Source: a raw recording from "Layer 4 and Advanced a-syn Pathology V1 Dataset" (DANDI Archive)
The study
Alpha-synuclein preformed fibrils, which seed Lewy-like aggregates, were injected into mouse primary visual cortex (V1), and neuronal calcium was imaged there in vivo, in layer 4 (3-6 months after injection) and, in other mice, at an advanced stage of pathology (11-13 months).

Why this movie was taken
It is one of many runs collected to follow V1 activity after injection. Live Scnn1a-Cre:GCaMP8s mouse 1303, 6 months after injection; the file does not say whether it received fibrils or was a control. The run is labelled DG, read as drifting gratings; stimulus times are not stored. Two-photon imaging of GCaMP8s, targeted mainly to layer 4 excitatory neurons; it brightens when they fire and does not label aggregates. Left: fluorescence. Right: rise above baseline (dF/F against each pixel's 30th percentile, black 0%, white +78%) in the same field; fine speckle is noise, embossed edges are tissue motion. The clip is 59.6 s, 150 frames about 0.4 s apart, each averaging 4 raw frames (10 Hz), excerpted from raw frames 492-1091 of 1500. Frames were rigidly aligned (largest shift 4 px), downsized and smoothed; bleaching was not corrected. Spatial scale is not recorded; orientation may be rotated or mirrored.

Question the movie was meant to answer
Which cells in this V1 field change their calcium signal during the visual stimulation run, when, and how strongly or synchronously, if at all?

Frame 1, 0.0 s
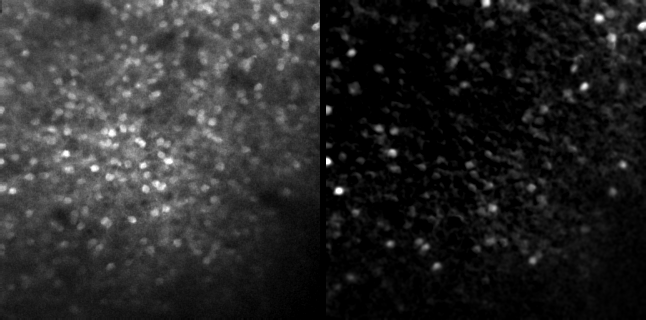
Layer 4 excitatory neurons in mouse V1 take visual input from the thalamus (dLGN), amplify it through recurrent connections and pass it mainly to layer 2/3. Many are tuned, so a drifting grating should drive cells that match its orientation and direction while others stay quiet or are held down by local inhibition. When a neuron fires, calcium enters through voltage-gated channels and binds GCaMP8s, whose fluorescence rises quickly and outlasts the spikes. Seeded alpha-synuclein could disturb this balance by impairing synapses or excitability, but nothing here shows aggregates, and this mouse's treatment is unknown.

The network is in a sparse, desynchronised state as the clip opens. Hundreds of somata are visible, densest in a central cluster, within a haze of labelled neuropil and out-of-focus cells; the dark patches are probably blood vessels. Yet only a few dozen scattered cells stand clearly above their own baseline, a handful strongly, and most of the brightest lie outside the central cluster. Many resting-bright cells in that cluster show little rise, so their brightness probably reflects indicator level or steady calcium rather than a current burst. Neuropil there is near baseline, arguing against a field-wide volley. Whether a grating is on now cannot be told.

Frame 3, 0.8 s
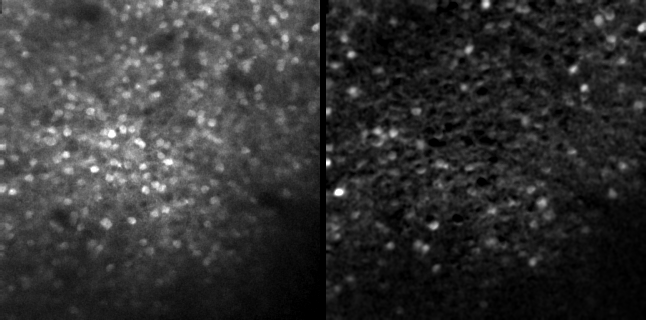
The local network moves from near-baseline toward a weak, diffuse rise, while its strong activity stays confined to scattered cells. Over 0.8 s the neuropil climbs across the field from about 2% to 11% above baseline, in two steps. This probably reflects many small calcium signals in labelled dendrites and axons, plus out-of-focus somata, as shared input or arousal rises. Cell-sized dark holes within it fit somata that did not join in. An axial shift is a weaker explanation, because quiet somata keep their contrast against their surroundings as the haze grows; one step in a recording without stimulus times still cannot show what drives it.

The active set barely changes in size, at about 30 of some 380 somata. A few cells in and below the central cluster newly rise. One bright cell there and one near the upper right dim, but the tissue is smeared in this frame, so that is not secure evidence that their firing stopped. One cell near the left edge stays strongly elevated, suggesting sustained firing. Most somata stay out of it, which argues against a synchronous somatic burst.

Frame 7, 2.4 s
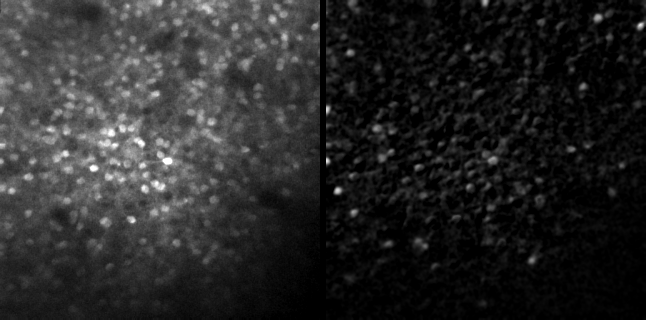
The network stays sparse and desynchronised, with small sets of layer 4 neurons taking turns. A local group left of the central cluster rises together, is strongest around 1.2 to 1.6 s, then fades. One cluster neuron climbs from about 1.2 s, peaks near 1.6 s and declines, a rise and slower fall that fits a brief burst followed by calcium clearance. The persistently active left-edge cell remains elevated but weakens by 2.4 s, so its firing has probably slowed. Another neuron, at the cluster's far side, brightens only at 2.0 to 2.4 s. Shared input or recurrent connections could explain the grouped cells, but grating tuning cannot be tested without stimulus times.

The diffuse signal holds at roughly 10% from 1.2 to 2.0 s and drops to about 3% at 2.4 s, while the number of clearly active cells halves. Quiet somata do not regain contrast as it falls, so this fits waning neuropil activity better than refocusing. The embossed edges mark a lateral shift of under a pixel, which makes weak single-cell rises at 2.4 s uncertain.

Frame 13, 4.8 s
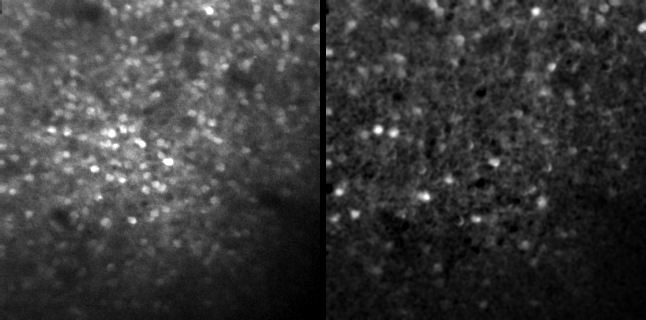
The network goes from a lull to renewed, partly coordinated firing in a small subset of layer 4 neurons. dF/F falls across the field until 3.6 s, but one upper-right neuron starts to respond at 3.2 s and stays about 40 to 50% above its own surroundings through 4.8 s, so it probably keeps firing through the lull. From 4.0 s, two neighbours left of the central cluster climb and stay strong through 4.8 s, and one of them was already raised at 2.4 s. Several separate cells in and below the cluster join by 4.4 s, and another near the upper edge brightens further by 4.8 s. Sustained rises suggest continued spiking, while one cell right of the cluster peaks at 4.4 s and fades. Shared visual drive or arousal could recruit such a group, but most somata do not join.

The haze swings from about 10% below baseline at 3.6 s to 8% above at 4.0 s and 17% at 4.8 s, in step with the active cells, which rise from 8 to 25 by 4.4 s. Quiet somata gain rather than lose contrast, and dim and bright tissue change by similar percentages, so neither defocus nor added light explains it well. Neuropil activity is the likeliest source; dark soma-shaped holes then mark cells that stayed silent.

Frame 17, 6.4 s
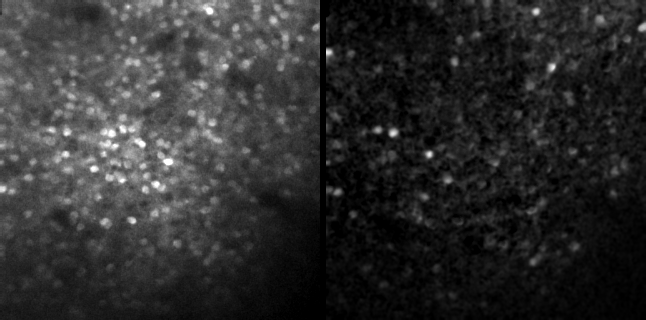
The co-active layer 4 group breaks up as its cells stop firing at different times, returning the network to sparse activity. The two neighbours left of the central cluster separate: one stays strong through 6.0 s, then drops by 6.4 s, while the other dips at 5.2 s and recovers to become the brighter. That second rise suggests renewed spiking rather than slow calcium clearance, so the pair's shared rise at 4.0 s need not mean they keep a common drive. Different tuning or local inhibition could separate them.

A small upper group is raised together at 5.2 to 5.6 s and then fades, and several cells in and below the cluster also decline. One cluster neuron rises abruptly at 6.4 s, fitting a new burst, while an upper-right neuron stays strong.

The haze thins from 17% above baseline at 4.8 s to 11% at 5.2 s and 8% at 6.4 s, as the clearly active cells fall from 26 at 5.2 s to 13. The parallel decline fits less neuropil activity. Embossing at 5.6 to 6.0 s marks a small lateral shift of the tissue, which affects weak cells more than the diffuse signal.

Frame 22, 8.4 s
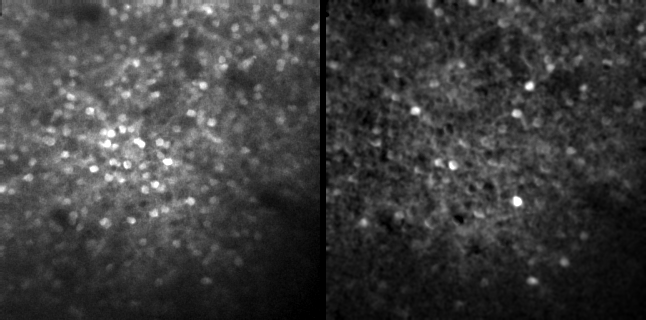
The active layer 4 set turns over almost completely; of some 13 clearly active somata at 6.4 s, only the persistent upper-right neuron is still clearly active at 8.4 s. Of the neighbours left of the central cluster, one has faded by 7.2 s and the other lingers weakly to about 8.0 s, and the cluster neuron that fired at 6.4 s declines, as expected when spiking stops and calcium is cleared. Meanwhile a neuron right of and above the cluster climbs from 6.8 s and stays strong through 8.4 s, suggesting continued spiking. Below and to the right, one cell rises at 6.8 to 7.2 s and fades, then a separate cell close by jumps at 8.0 s. Two adjacent cluster cells and two in the upper field strengthen at 8.4 s, so recruitment is staggered.

Smeared somata, which lose about a tenth of their contrast, show that the tissue moved at 7.2 s, when the haze is only modestly lower at 3%. By 8.4 s the somata are sharp again and the haze reaches 19% together with the new transients, which fits a real neuropil response. A new grating preferred by different cells could explain the changed membership, as could arousal or running; this episode cannot separate these.

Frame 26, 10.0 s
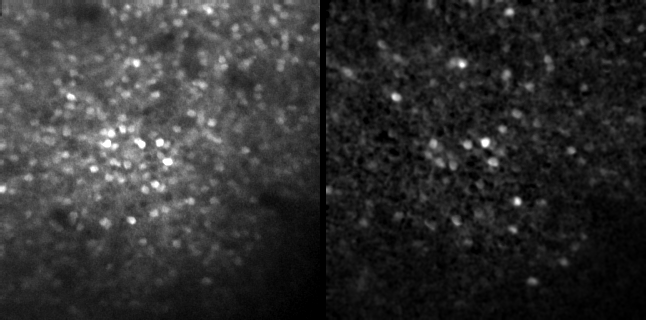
Activity reaches its widest extent since the first seconds, and the strongest new recruits are in the central cluster, where layer 4 neurons join in sequence rather than as one volley. About 27 of some 380 somata are clearly raised at 8.8 s. Two neighbours at the cluster's right side jump together then. One stays among the field's strongest responders through 10.0 s, alongside the lower-right cell that fired at 8.0 s, suggesting continued spiking, while its partner declines. A cell just below rises from 9.2 s, and others to the left join by 9.6 to 10.0 s. Recurrent excitation or similar visual preferences could link them, though their staggered onsets do not show that one drives another.

The earlier adjacent cluster pair, the upper-left cell and the upper-right neuron active since 6.8 s fade as calcium is cleared. An upper pair strengthens, and another upper-left cell rises sharply at 10.0 s.

The haze peaks at about 22% above baseline at 8.8 s and falls to 10% by 10.0 s as the active cells drop from 27 to 16, so it broadly tracks their firing. Embossing shows small tissue shifts, but quiet somata keep their contrast, so movement alone does not explain it.

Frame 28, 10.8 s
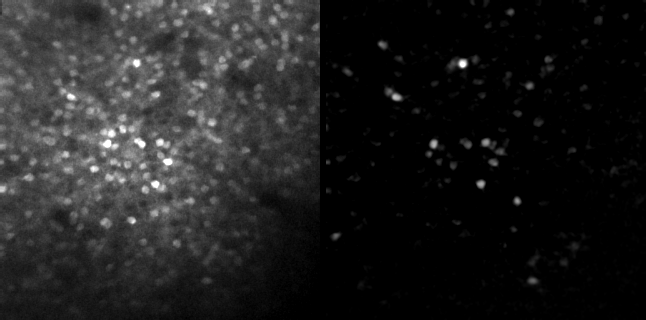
Layer 4 activity passes to another small set of neurons while the shared background collapses. At 10.4 s a neuron below the central cluster jumps from near baseline, and one on the cluster's left strengthens, both fitting new bursts. The cluster's earlier strong responder is already fading as calcium is cleared. The brighter cell of the upper pair climbs at 10.4 s and stays strong at 10.8 s, so it is probably still spiking. The upper-left neuron weakens only by 10.8 s, while its neighbour, newly raised at 10.4 s, persists.

Haze falls from about 10% above baseline at 10.0 s to 6% below it at 10.8 s, the first time since 3.6 s that it has dropped below baseline; the 7.2 s dip was much shallower, so there is no regular cycle to read as a repeating stimulus. The active cells thin from 16 to 11 over the same interval and somata stay sharp, which fits waning neuropil activity better than movement. The loss affects bright and dim tissue by a similar percentage, unlike added display light. Because the drop is shared, small declines in individual cells at 10.8 s need not mean that their firing stopped.

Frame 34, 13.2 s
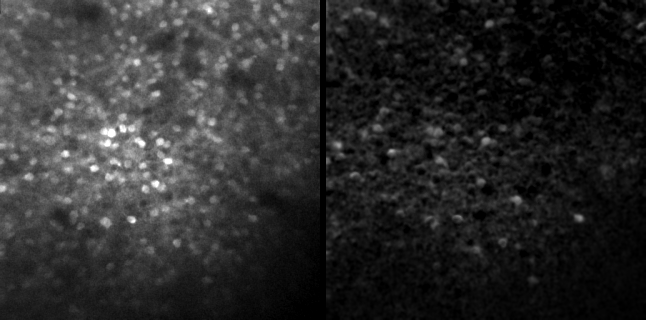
The local network sinks into a lull as the last active set dies away, then a few different layer 4 neurons fire. The brighter cell of the upper pair, the upper-left neuron and the small group in and below the central cluster weaken from 10.8 s. Measured against their surroundings most keep declining until about 12.4 s, when only two somata remain clearly active. The upper cell takes about 2 s to fall, so its spiking probably tapered off while calcium was cleared. A neuron left of the cluster climbs from 12.0 s to a peak at 12.8 s, another below the cluster rises at 12.4 s, and an isolated cell at the lower right jumps at 12.8 s, fitting a burst.

The haze stays 7 to 12% below baseline through 12.4 s and then returns within one sample, mainly in the lower half of the field and hardly at all above. This local return, with quiet somata unchanged in contrast, fits regional neuropil activity rather than a change in light or focus common to the whole field. Embossing and crescent-shaped somata mean that the weaker single-cell rises are less certain.

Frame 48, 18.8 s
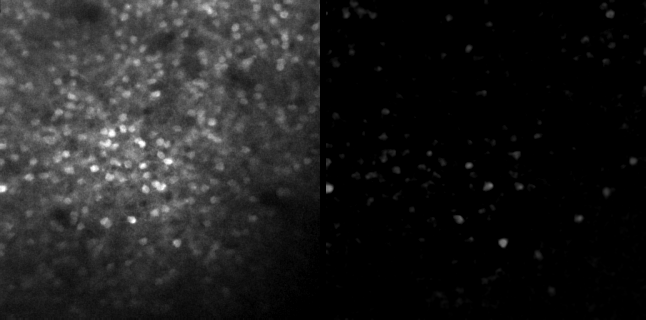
The local network goes through a lull and then recruits another small set of layer 4 neurons within about a second. The isolated lower-right cell peaks near 14.0 s, sinks to about half by 15.6 s and then rises again to nearly its first peak at 16.0 to 17.2 s before tapering, a second rise that needs renewed spiking. Most other cells are weak at 15.2 s. By 16.0 s two cluster neurons are strong together, and both remain raised at 16.8 s. One has faded by 18.0 s while the other remains moderately raised, so their shared onset does not lead to shared duration. Upper-field cells peak at 16.4 to 16.8 s. A neuron below the cluster jumps at 17.2 s and holds through 18.4 s, and a left-edge cell stays active from 16.0 s, suggesting continued spiking.

The haze returns at 16.0 s and peaks near 9% at 16.4 s as clearly active cells rise from 3 at 15.2 s to about 20, which fits shared input reaching neuropil and somata together. It falls about 8% below baseline by 18.8 s, when only a handful of cells still stand out.

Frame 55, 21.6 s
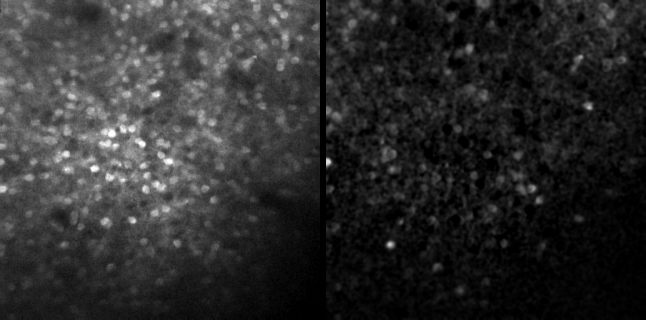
The active layer 4 set is replaced by a small group left of the central cluster and a few scattered neurons. The earlier cell below the cluster, the cluster neuron and the old left-edge cell fade from 18.8 s as calcium is cleared. The left-hand group is visible by 19.6 to 20.0 s and is strongest at 20.4 s; it stays weakly raised, by about 10 to 25% after allowing for the haze, through 21.6 s, so some spiking probably continues. A lower-left neuron, barely raised at 20.0 s, jumps at 20.4 s, is the strongest in the field at 20.8 s and remains high, fitting a burst with continued firing. A different left-edge cell rises at 20.4 s, eases and rises again to a strong response at 21.6 s, when a right-field cell also jumps.

The haze appears at 19.6 s and returns across the field at 21.6 s. In between, at 20.4 s, it survives only in the lower field, where the group and the lower-left neuron are active, and by 20.8 s it is gone. Such a regional signal favours local neuropil activity. At 21.6 s quiet somata are no blurrier, so soma-shaped holes more likely mark silent cells than an axial shift.

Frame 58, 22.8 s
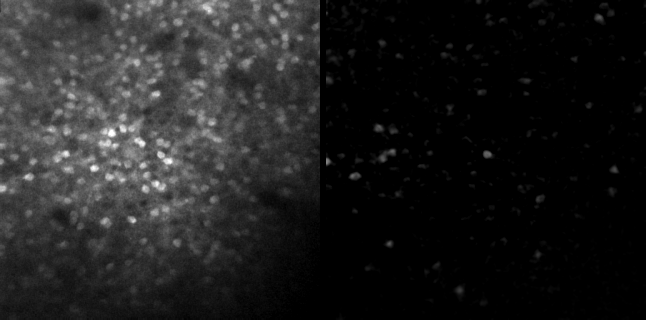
Layer 4 activity passes to a few new neurons as the previous strongest responders decline. A cell at the central cluster's right side, only weakly raised at 21.6 s, jumps at 22.4 s together with a neuron left of the cluster, and one near the right edge, already rising at 22.0 s, strengthens with them. All three are still raised at 22.8 s, when most of the field is at baseline, so they are probably truly active. Their near-shared onset fits a common input, but with so few distant cells coincidence is also possible.

The left-edge neuron, the lower-left neuron and the right-field cell fade over the same second, as expected when spiking slows and calcium is cleared. The left-hand group remains partly raised, and two neighbours above it stand out at 22.8 s.

The haze falls from about 4% above baseline to 6% below it between 22.4 and 22.8 s, almost everywhere, while somata stay about equally sharp. Uniformity does not rule out neuropil, because in layer 2/3 of mouse V1 neuropil fluctuations are coherent over at least 200 µm (PMC5519560). With few cells active, shared input may simply have waned, though a change in overall gain cannot be excluded.

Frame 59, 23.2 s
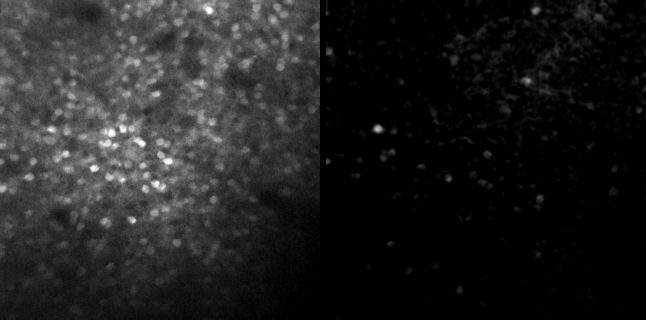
Activity moves on again within 0.4 s, as last second's responders decline and a few other layer 4 neurons rise. The cluster's right-side neuron and the cell left of the cluster, raised together at 22.4 s, have both dropped sharply, and the right-edge cell has weakened too. Their bursts were probably short, with calcium already being cleared. Of the two neighbours above the left-hand group, one climbs to become the field's strongest responder while the other stays weak, so nearby cells again do not share a response. A neuron near the upper edge and another below and slightly left of it jump from near baseline, and one low in the cluster rises modestly, fitting new bursts.

Haze reappears faintly, mainly in the upper right around these two upper neurons, while the rest of the field stays dark. Local neuropil activity could produce this, and a uniform change in stray light would not, but uneven axial movement or tilt remains possible. One frame cannot separate them.

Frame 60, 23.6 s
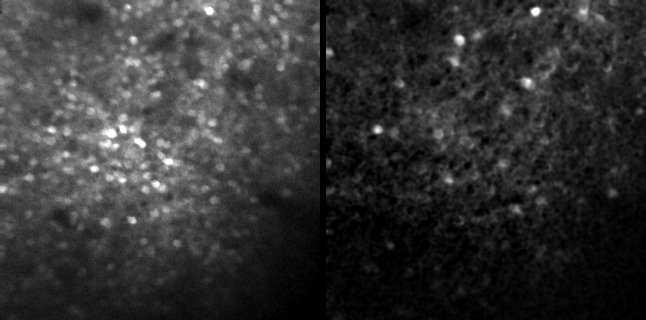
Layer 4 recruitment builds in the upper field, where a small set of neurons now fires together. The two upper neurons that rose at 23.2 s climb further, so their spiking has probably continued rather than ending after one brief burst. A third neuron to their left jumps from near baseline to match them, and a cell just below it rises more weakly. These increases far exceed the surrounding background. Shared visual drive or arousal could recruit such a group over two successive samples, but most neighbouring somata do not join. The strong cell above the left-hand group stays raised while its neighbour remains weak.

The haze, mainly upper right at 23.2 s, now covers the upper and central field, rising to about 8 to 14% there but only 1 to 6% along the lower margin. Its growth in the same region as these bursts, without blurring of quiet somata, fits a neuropil response, with the soma-sized dark holes marking cells that stayed silent. The neuron low in the cluster strengthens to about 40% above its surroundings, so it is active too; the other modest rises there are less certain.

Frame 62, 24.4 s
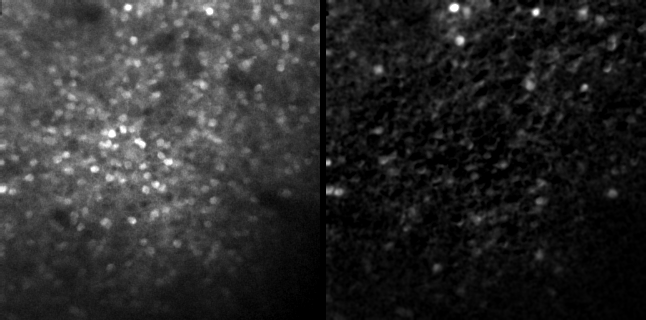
The co-active upper group breaks up as its neurons fall out of step, and layer 4 activity passes to new cells. The neuron near the upper edge and the one to its left that joined at 23.6 s remain strong, suggesting continued spiking. By contrast, their partner lower in the upper field and the weak cell beneath the left one decline through 24.4 s, fitting reduced firing and calcium clearance. Another upper-edge neuron, above that left cell, jumps at 24.0 s and is among the field's strongest responders at 24.4 s. An upper-left cell and two adjacent left-edge cells rise from 24.0 s and stand out by 24.4 s. The group's shared recruitment therefore again does not give a shared duration. Different tuning or local inhibition could separate the cells.

The strong cell above the left-hand group fades too. The neuron low in the cluster falls smoothly over two samples, as expected for a short burst followed by clearance. The haze halves, from about 12% to 6%, as the upper group splits; diagonal embossing across the centre shows a small lateral shift, so weak single-cell changes there should not be over-read.

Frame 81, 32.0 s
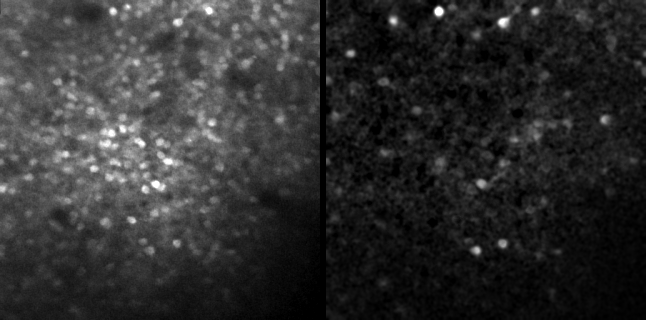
Layer 4 activity moves through several small sets, then a new upper-edge group is recruited as the previous one winds down. The upper-edge neuron that jumped at 24.0 s sags around 26.0 to 26.8 s, returns to a strong level at 27.2 s, holds it to about 29 s and is well down by 32.0 s, so its firing was renewed. Its partner below fades after 25.6 s while a neuron beneath that peaks near 26.8 to 27.2 s, another staggered handover. A neuron low in the cluster and one farther below peak at 30.0 to 30.4 s and are still the strongest at 30.8 s, when the rest of the field is nearly silent, so their activity is convincing. By 31.6 s the lower one has weakened and its neighbour overtakes it.

At 31.6 s three separate upper-edge neurons jump within one 0.4 s sample and stay strong at 32.0 s, the tightest shared onset so far, fitting a common visual or arousal input. Smooth haze returns with them, from about 8% below baseline at 30.8 s to 9% above at 32.0 s, as active cells rise from 3 to 10. Quiet somata stay sharp, so neuropil activity is the better explanation.

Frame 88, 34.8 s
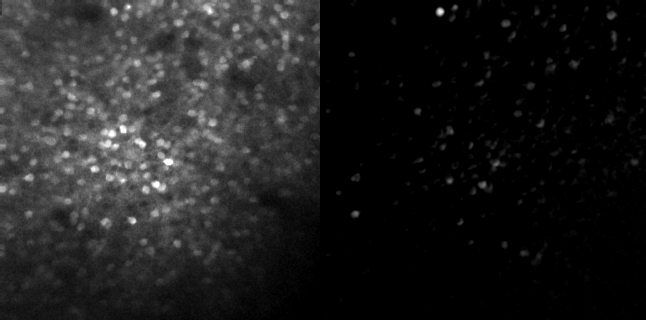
The co-active upper-edge group breaks up, leaving one neuron firing as layer 4 sinks into another lull. Three upper-edge cells stay strong through 32.8 s, but two decline by 33.6 s and are near baseline by 34.4 s. The third remains high at 34.8 s, when most of the field is dark, so it is probably still spiking. A shared onset again does not fix how long each cell responds; tuning, adaptation or inhibition could separate them.

The neuron low in the cluster peaks again at 33.2 s and then tapers gradually to 34.8 s, while the pair farther below fades slightly earlier. Two left-edge cells rise at 34.4 s and weaken by 34.8 s, fitting short bursts.

A local patch right of the cluster, with several somata and surrounding haze, dissolves by 34.0 s and may include real neuropil activity. Elsewhere the haze peaks near 13% at 33.2 s, when about 14 somata are clearly active, and falls about 8% below baseline by 34.8 s, when only three are. Embossing appears on the way down, but quiet somata hold their contrast, so waning neuropil activity fits better than movement.

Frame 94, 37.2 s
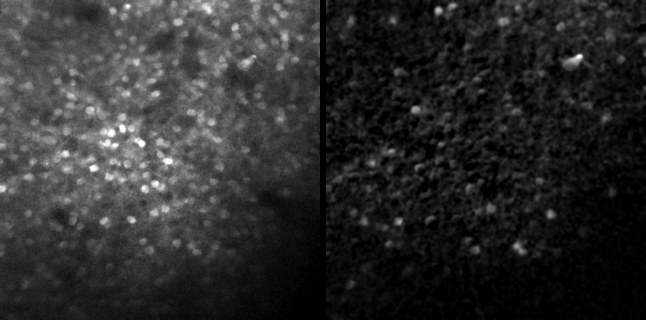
The network falls to its quietest state of the recording so far, then layer 4 neurons restart in a staggered way. At 36.0 s the shared signal is about 15% below baseline and only one soma, the upper-edge neuron that outlasted its partners, is clearly raised. Measured against its surroundings that cell declines over more than a second rather than dropping at once, then strengthens again by 36.8 to 37.2 s, which suggests renewed spiking. At 36.4 s, while most of the field is still dark, a pair below the cluster, a neighbour to their right and a lower-left cell rise. The pair holds weakly to 37.2 s, while the neighbour strengthens, so its firing probably continues.

A new upper-right cell beside a dark, probably vascular patch appears at 36.8 s and is the strongest responder by 37.2 s. Its elongated body and attached process could be a soma and dendrite filling with calcium during a burst, but the tissue shifts just then and may have brought it into focus.

The haze returns just after the lower cells start, reaching 8% by 37.2 s as active cells rise from 1 to 13. Embossing accompanies it, so movement may add to a neuropil response.

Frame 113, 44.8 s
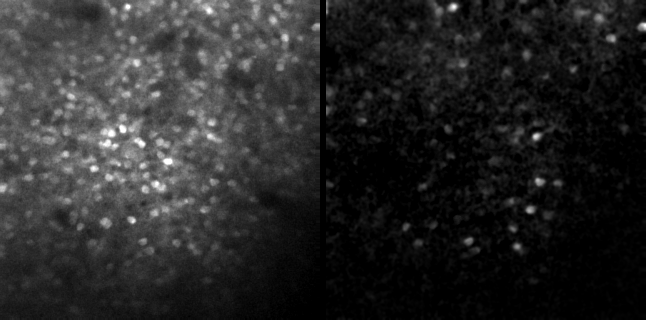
Layer 4 firing nearly lapses and then resumes, with several neurons responding more than once. The elongated upper-right neuron falls from 37.2 s and is weak by 38.4 s while its body can still be made out, so a short burst followed by calcium clearance is likely, although quiet somata lose up to a tenth of their contrast from 38.4 to 39.2 s and a focus change remains possible. A right-edge cell jumps at 40.0 s, one to the lower right of the cluster at 40.4 s, and an upper-edge neuron strengthens at 40.8 s, when all three are strong together and a row of cells below the cluster is more weakly raised. A common visual or arousal input could recruit them, but their onsets are spread over about 0.8 s and they soon diverge: the right-edge cell is near baseline by 42.4 s, and the lower-right cell tapers.

The neighbour to the right of the pair active at 36.4 s peaks again at 43.2 to 43.6 s, and the upper-edge neuron recovers by 44.8 s, fitting renewed spiking. A cell right of the cluster and one beside the fading lower-right cell are also strong by then.

Haze reaches about 12% with the 40.8 s recruitment, so neuropil probably contributes, and is near 3% by 44.8 s while separate somata remain active.

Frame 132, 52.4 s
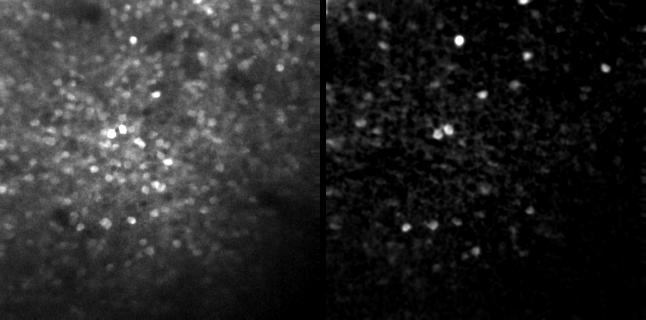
Layer 4 activity moves from the lower and right field into a few upper neurons, several of which keep firing for seconds. The cells raised right of and below the cluster at 44.8 s have mostly faded by 47.2 s, as calcium is cleared. An upper-left neuron rises by 46.0 s, peaks near 47.2 s and tapers. Another upper neuron, raised from 47.2 s, holds a plateau to about 49.6 s, sags at 50.8 s and then climbs again from 51.2 s to become the field's strongest by 52.4 s. Because GCaMP8s fluorescence halves within a fraction of a second in other preparations (about 0.2 s in fly neurons, PMC10060165), this suggests sustained and then renewed spiking. A neuron between it and the cluster rises from 48.0 s, sits at or near the display ceiling from 49.2 to 50.8 s, then declines. Their overlapping but offset responses fit differing tuning or adaptation under a common drive, though independent firing is possible.

By 52.4 s two adjacent cluster cells jump together from near baseline. Both are bright at rest, so that brightness does not mean they cannot respond.

Embossing at 48.8 s makes weak cluster signals doubtful, but the strong upper cells survive when the haze falls below baseline at 51.2 s.

